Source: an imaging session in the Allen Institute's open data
# A motor cortex neuron earns water during cholinergic pulses, then briefly stops following them

In this mouse, one neuron in motor cortex controlled a water spout. Around that neuron ran cholinergic axons, the fibres that bring acetylcholine to cortex from the basal forebrain, and their activity could be watched at the same time in a second colour.

The axons pulsed together every two or three seconds, in step with small movements of the animal. The neuron's bursts rode on those pulses, its signal rising just after theirs, and it was almost never active while the axons were quiet. Then, for 72 seconds, the partnership broke. The axons went on pulsing at about their usual rate and height, the neuron mostly stopped bursting, and the mouse missed six trials in a row. A cholinergic pulse thus accompanied most bursts but did not guarantee one, and both may simply follow the animal's actions.

All of this comes from six and a half minutes in one animal, and none of it tests cause.

## The system and the experiment

Cholinergic neurons of the basal forebrain send long, highly branched axons through the cortex. Other work has given them two jobs. They report behavioural state: their axons become active across the dorsal cortex whenever a mouse twitches, whisks or walks (Collins and colleagues, eLife, 2023). They also report outcomes: they respond to rewards, and more strongly to surprising ones (Hegedüs and colleagues, iScience, 2022). Either message could help a cortical circuit learn which of its activity patterns pays.

A brain-computer interface makes that problem concrete, because the experimenter decides which neuron matters. Each trial starts with the spout withdrawing and a tone sounding. Whenever the chosen cell, called the conditioned neuron, is brighter than a threshold, the spout steps toward the mouse. If it arrives within ten seconds, the next lick releases water. Mice typically improve at this within tens of trials (Daie and colleagues, bioRxiv preprint, 2026).

The mouse here was a 15-week-old male. Its cortical neurons carried the red calcium indicator jRGECO1a, in a line that mainly labels excitatory cells. Its cholinergic neurons carried a green, axon-targeted indicator, jGCaMP8s, delivered a month earlier by a virus injected at basal forebrain coordinates. This reports calcium in the axons, not acetylcholine release itself. The microscope followed 146 of the more active neurons in a patch of primary motor cortex about 0.56 mm wide, at 19 frames per second. The depth was not noted; the task normally uses layer 2/3.

The recording covers the last 40 or so trials of the day. The mouse earned water on 29 of the 40 imaged trials, typically needing two bursts and 4.2 seconds to bring the spout in. The spout followed the neuron with a variable delay of about half a second. No pupil or body video was available. The evidence for movement is licking, together with small shifts of the brain under the microscope, which show when the animal moved but not what it moved.

## The cholinergic axons pulse together, in time with movement

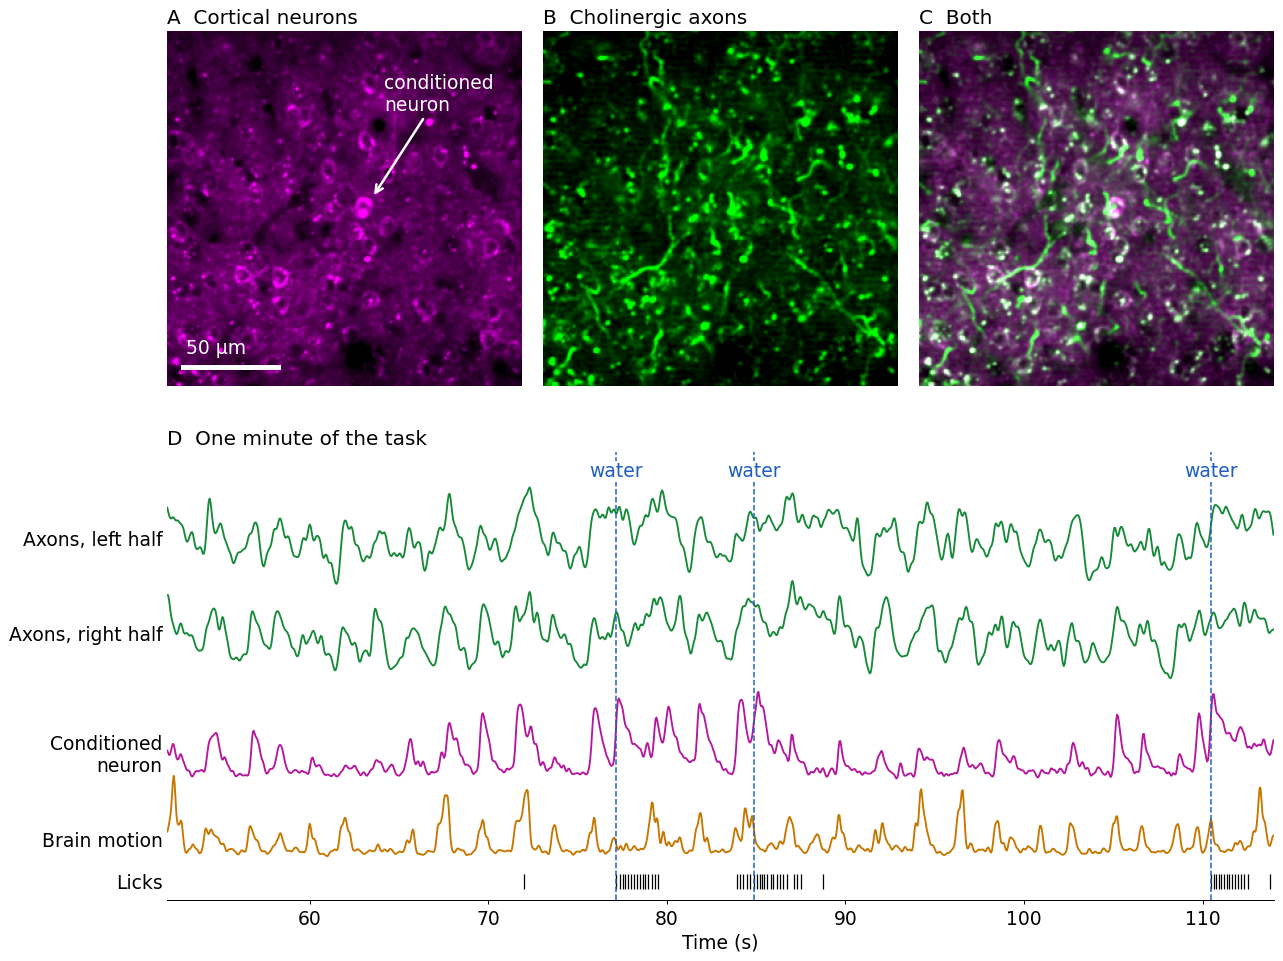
The upper panels show part of the field, with thin green fibres winding among the cell bodies. One passes right beside the conditioned neuron. The specks that glow in both colours are apparently inert deposits, not axons. The traces below show that axons in the left and right halves of the field told nearly the same story. Their pooled signals correlated at 0.76 on held-out data, with no measurable lag. Even the outer thirds, at least 200 µm apart, correlated at 0.63.

That shared signal came in pulses, 126 in all, with a median spacing of 2.5 seconds. Away from licking, a pulse lasted about 0.9 seconds. Most of the time the pulses kept company with jolts of the brain. Brain motion alone predicted 44% of the variance in the axon signal on held-out trials, and motion plus licking predicted 52%.

A moving brain can fake such a signal by carrying thin fibres in and out of focus, but the tissue supplied its own control. Of 77 small sites lying on green fibres, 40 reliably followed the signal from the opposite half of the field. Only 5 of 50 bright specks did so, while 11 went the other way. Between the lowest and highest fifths of the shared signal, the median fibre site brightened by 22% and the median speck by 2%. Motion therefore leaves some mark, but it does not account for the pulses.

The probable mechanism is a common drive to the basal forebrain that accompanies each movement, as the work of Collins and colleagues suggests. Some of the unity may also be anatomical, since many of these fibres could be branches of a few parent cells. Individual fibres were too dim to reveal any private messages.

## The conditioned neuron bursts just after the axons rise

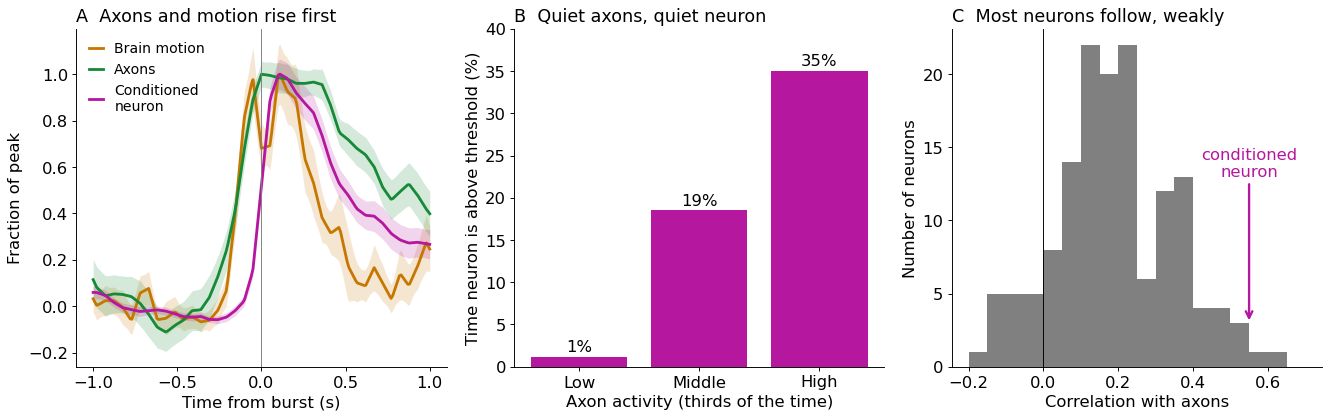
The conditioned neuron produced 136 bursts, which typically raised its fluorescence by about 150%. In 121 of them (89%) the axons were above their median level, where chance would give half. Only one burst came while the axons were in the lowest third of their range. The neuron was above the spout-moving threshold for 1% of the time when the axons were low, 19% when they were middling and 35% when they were high (panel B).

The order of events was clearest in 46 bursts that rose from a quiet baseline, away from licking (panel A). The axons reached half their peak 0.13 seconds before the neuron did, with a 95% interval of 0.10 to 0.16 seconds. The green indicator is faster than the red one, which could explain some or much of this lead. The red neuropil, the mesh of fine processes between cell bodies, led by only a few hundredths of a second. But brain motion rose just as early as the axons, so the neuron seems to join an event that is already under way.

Movement is the obvious rival to acetylcholine, and it is a strong one. A jolt accompanied 90% of bursts, against 55% of randomly shifted times, and the brain typically moved about 1.6 µm. Yet the axons carried information that these measures of movement lacked. Motion and licking predicted 35% of the neuron's variance on held-out trials, and adding the axons raised that to 41%. Axons and movement rarely came apart, though. The axons were high for only about five seconds in all while the brain was still and the mouse was not licking.

The simplest explanation is that a single command to act reaches the muscles, the basal forebrain and motor cortex together, and that the axons report it more faithfully than brain motion does. Acetylcholine might also make the neuron easier to excite, but this is a guess. In visual cortex, stimulating cholinergic axons did not by itself drive neurons, and it enhanced responses in layer 5 but not in layer 2/3 (Yogesh and Keller, eLife, 2024).

## The conditioned neuron belongs to a scattered group

Most of the recorded neurons rose with the same pulses. Of the 146, 109 followed the axons more closely than time-shifted controls allowed, and 8 went against them. With the surrounding neuropil glow subtracted in full, the counts were 87 and 11. For a typical cell the tie was weak, a correlation of 0.18. The conditioned neuron stood third of 146, at 0.56 (panel C above). It also had the cleanest signal in the field, which flatters it, but it still ranked seventh after allowing for noise.

Although only one cell was being rewarded, that cell did not act alone. Twenty-five others correlated with it above 0.3, or 18 with full neuropil subtraction. Neurons more than 50 µm away together predicted 55% of its variance on held-out trials.

Nearness conferred no advantage. These partners lay a median of 217 µm from the conditioned neuron, compared with 193 µm for all cells, and its closest functional match was almost 300 µm away. Across the whole population, pairs 20 to 100 µm apart correlated at 0.09 on average and pairs more than 300 µm apart at 0.08.

The circuit also had more than one way to be active. A separate set of 22 neurons fired together in about a dozen large events, all while the axons were above average. These cells correlated with one another at 0.29 but with the conditioned neuron at only 0.05. A high cholinergic signal could therefore accompany quite different cortical patterns. Probably each group shares inputs or connections related to a particular action, while the axons respond to actions of many kinds.

## The neuron bursts again when licking begins

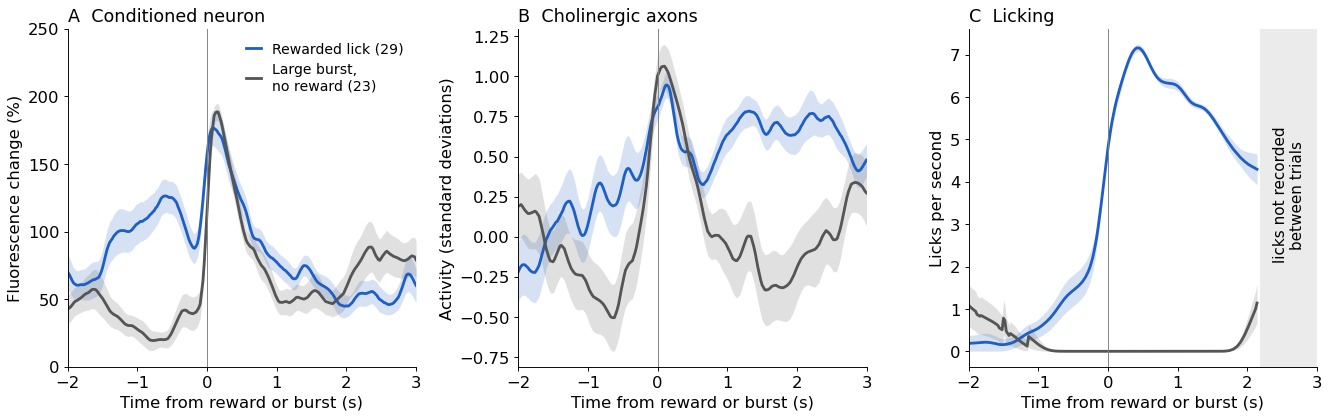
The conditioned neuron had two peaks on a successful trial (panel A, blue; shading shows standard errors). The first, broad one brought the spout in, as the rules required. The second came at the rewarded lick, when the spout had already arrived and more activity could earn nothing. A fresh burst began within a quarter of a second of 20 of the 29 rewards, where chance would give about 5.

This looks like a response to water, but the start of licking fits better. When the rewarded lick followed at least half a second without licks, the neuron burst on 16 of 17 trials. When the mouse was already licking, the same water brought a burst on only 4 of 12, although the neuron was then still bright from its last burst, which could hide a new one. It also burst at 8 of 12 lick bouts that began without reward, but these came during the spout's final approach, when bursts were common anyway.

The spout's arrival was not the trigger. On the eight trials in which the mouse left the arrived spout untouched for more than half a second, the neuron's activity fell at arrival. On seven of them it burst again with the late lick.

The neuron did not follow licking itself for long. Its signal fell back within about a second, while the tongue continued at around six licks per second. Across the field, 25 neurons rose at the rewarded lick, whereas only 6 responded to the start of a trial. The conditioned neuron showed no dependable response to trial onset, though cells are normally chosen for this task partly because they lack one.

This cell probably takes part in launching a movement, or in sensing its launch. A reasonable guess is that the mouse drove the interface by repeatedly beginning to reach for a spout that was still too far away. The lick sensor registers only contact, so it would have missed such attempts.

## After reward the cholinergic signal lasts longer but peaks no higher

If the axons were telling the cortex which bursts had succeeded, rewards should stand out from bursts that earned nothing. In the first 0.4 seconds they did not (panel B above). The axon signal stood 0.77 standard deviations above its mean after rewards, and 0.90 after 23 similarly large bursts with no reward or licking nearby. Those bursts came with larger jolts, but allowing for that still left no advantage for reward.

What set reward apart was duration. After an unrewarded burst the axons fell back within a second. After a reward they stayed up, averaging 0.67 standard deviations from one to three seconds later, against −0.07 without reward (p < 0.001). In that same window the conditioned neuron was equally active in the two cases, and the brain moved about equally.

The plateau coincided with drinking (panel C above), and the mouse was usually still licking when the lick record paused between trials. Licking is a likely source, but it cannot be separated from the water here. Nearly nine in ten licks came just after a reward, and licks and reward times predicted the axon signal equally well. The size of the plateau did not predict how quickly the next trial was solved (rank correlation 0.06, 28 trials).

The axons also rose briskly as trials began. After a miss, they rose around the withdrawal of the spout and the tone on all 11 occasions, by 1.3 standard deviations on average, and the mouse moved too. After a rewarded trial, when they were already high, the same event added only 0.15. They were not at a hard ceiling, since the largest jolts took them to 1.1 standard deviations above their mean, higher than reward did. The water was predictable, however, and predictable rewards are known to evoke less cholinergic activity.

Successful bursts were thus followed by seconds of extra cholinergic activity, whatever its origin. That might favour plasticity in recently active cells, but nothing here shows that it did.

## During a lapse, the axons carry on without the neuron

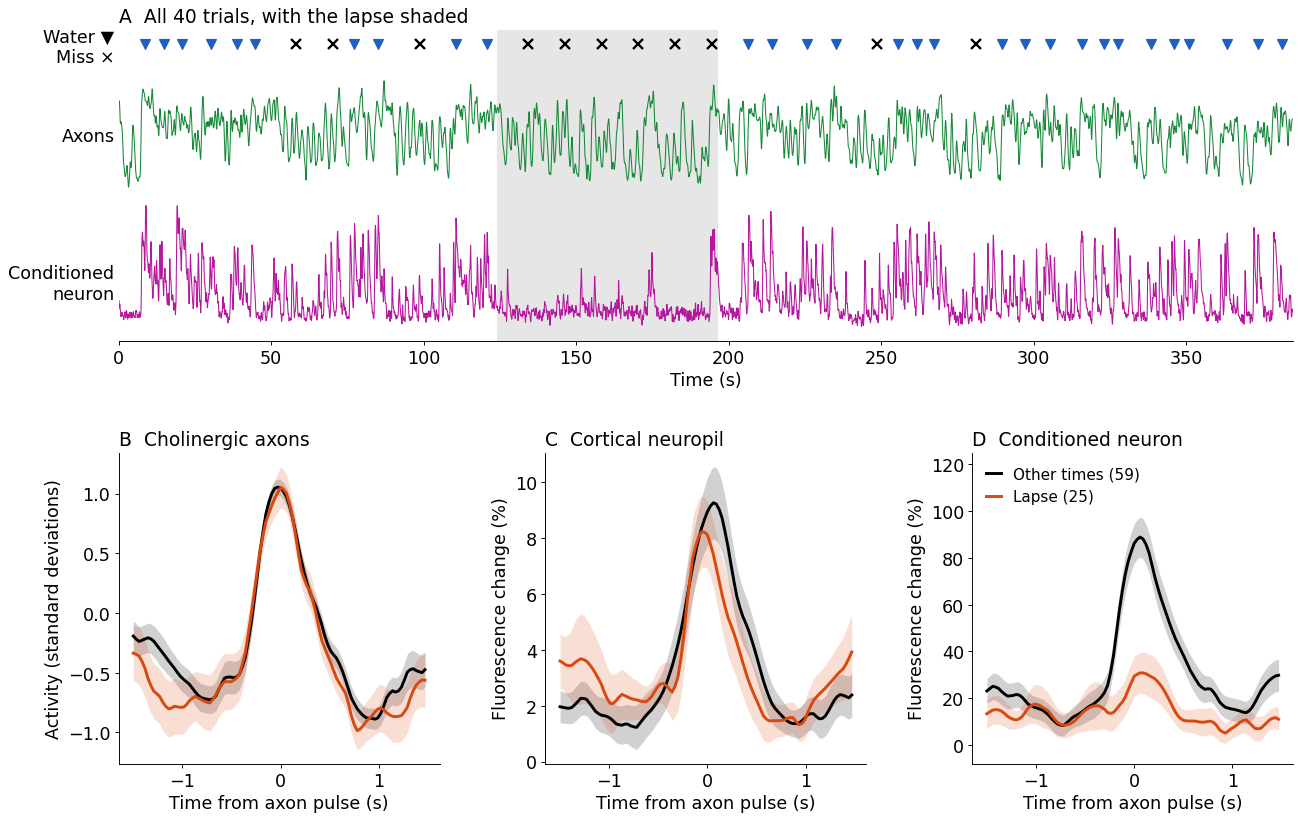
Six of the eleven misses came consecutively, in trials 14 to 19. Shuffled trial orders produced so long a run only 0.4% of the time. During these 72 seconds the conditioned neuron's burst rate fell from about 25 to 7 per minute. Some fall is guaranteed, because a quiet neuron is what makes a miss. The informative part is what the rest of the system did.

The cholinergic pulses continued. Counting only time away from licking, the axons pulsed 21.1 times per minute during the lapse and 21.5 times per minute outside it. The average pulses were almost identical (panel B), and the axons still rose at the start of each of the six trials that followed a miss in this run. The cortical neuropil reached a similar peak with each pulse, though from a somewhat higher starting level (panel C).

The neuron's answer changed (panel D). Outside the lapse, 40 of 59 pulses came with a burst. Inside it, only 5 of 25 did. Pulses from other times, matched for both height and brain motion, still brought a burst in 15 of 25 cases. The neuron's average response to a pulse shrank by about 85%. The responses of its 25 partners roughly halved, but so did those of the remaining cells, and on so few pulses neither decline is certain.

The neuron had not slipped out of focus. The inert specks were as bright during the lapse as in the preceding 44 seconds, when the neuron was bursting 27 times per minute. It then resumed abruptly, with a large burst at the very end of the sixth miss.

The mouse may still have disengaged, since even resting mice twitch and have cholinergic pulses. While it was waiting for the spout, the average axon signal was about 0.3 standard deviations lower in the lapse than in other trials, partly for lack of recent drinking. Jolts also thinned out, from 20 in the first half of the lapse to 8 in the second, although the neuron had fallen quiet before they did.

Cholinergic pulses were evidently not enough to recruit this cell. One guess is that the mouse stopped trying, or switched to a movement that does not involve the conditioned neuron. Another is that the neuron's excitatory input weakened slightly, and its firing threshold turned a small loss into near silence. A single lapse cannot separate the two.

## The neuron recovered, but showed no sign of learning

Successive sets of ten trials yielded 8, 3, 8 and 10 rewards. Measured from the lapse, that would look like learning. Measured from the beginning, the neuron had not detectably changed. Its mean fluorescence while driving the spout was 65% above baseline in the first ten trials and 56% in the last ten (p = 0.73), though so few trials could hide a modest gain. The median time to bring in the spout was 4.5 seconds at first and 4.2 seconds at the end.

The same neuron had already controlled the spout for 40 trials over the previous half hour, in four short blocks with different thresholds. The mouse succeeded on 27 of 28 trials under the three lower thresholds, one of them below the neuron's resting brightness, and on only 4 of 12 under the highest. The neuron did not grow steadily more active across the day. It spent 17%, 23%, 13% and 16% of those blocks above twice its resting brightness, and 21% of the final one.

This differs from the average improvement reported for the task. Any learning may have happened earlier, and the changing thresholds may have hindered it. The most economical guess is that little was needed. If this neuron already fired with an action the mouse made readily, one that also brought a cholinergic pulse, then repeating that action every few seconds would have been enough to bring the water in.

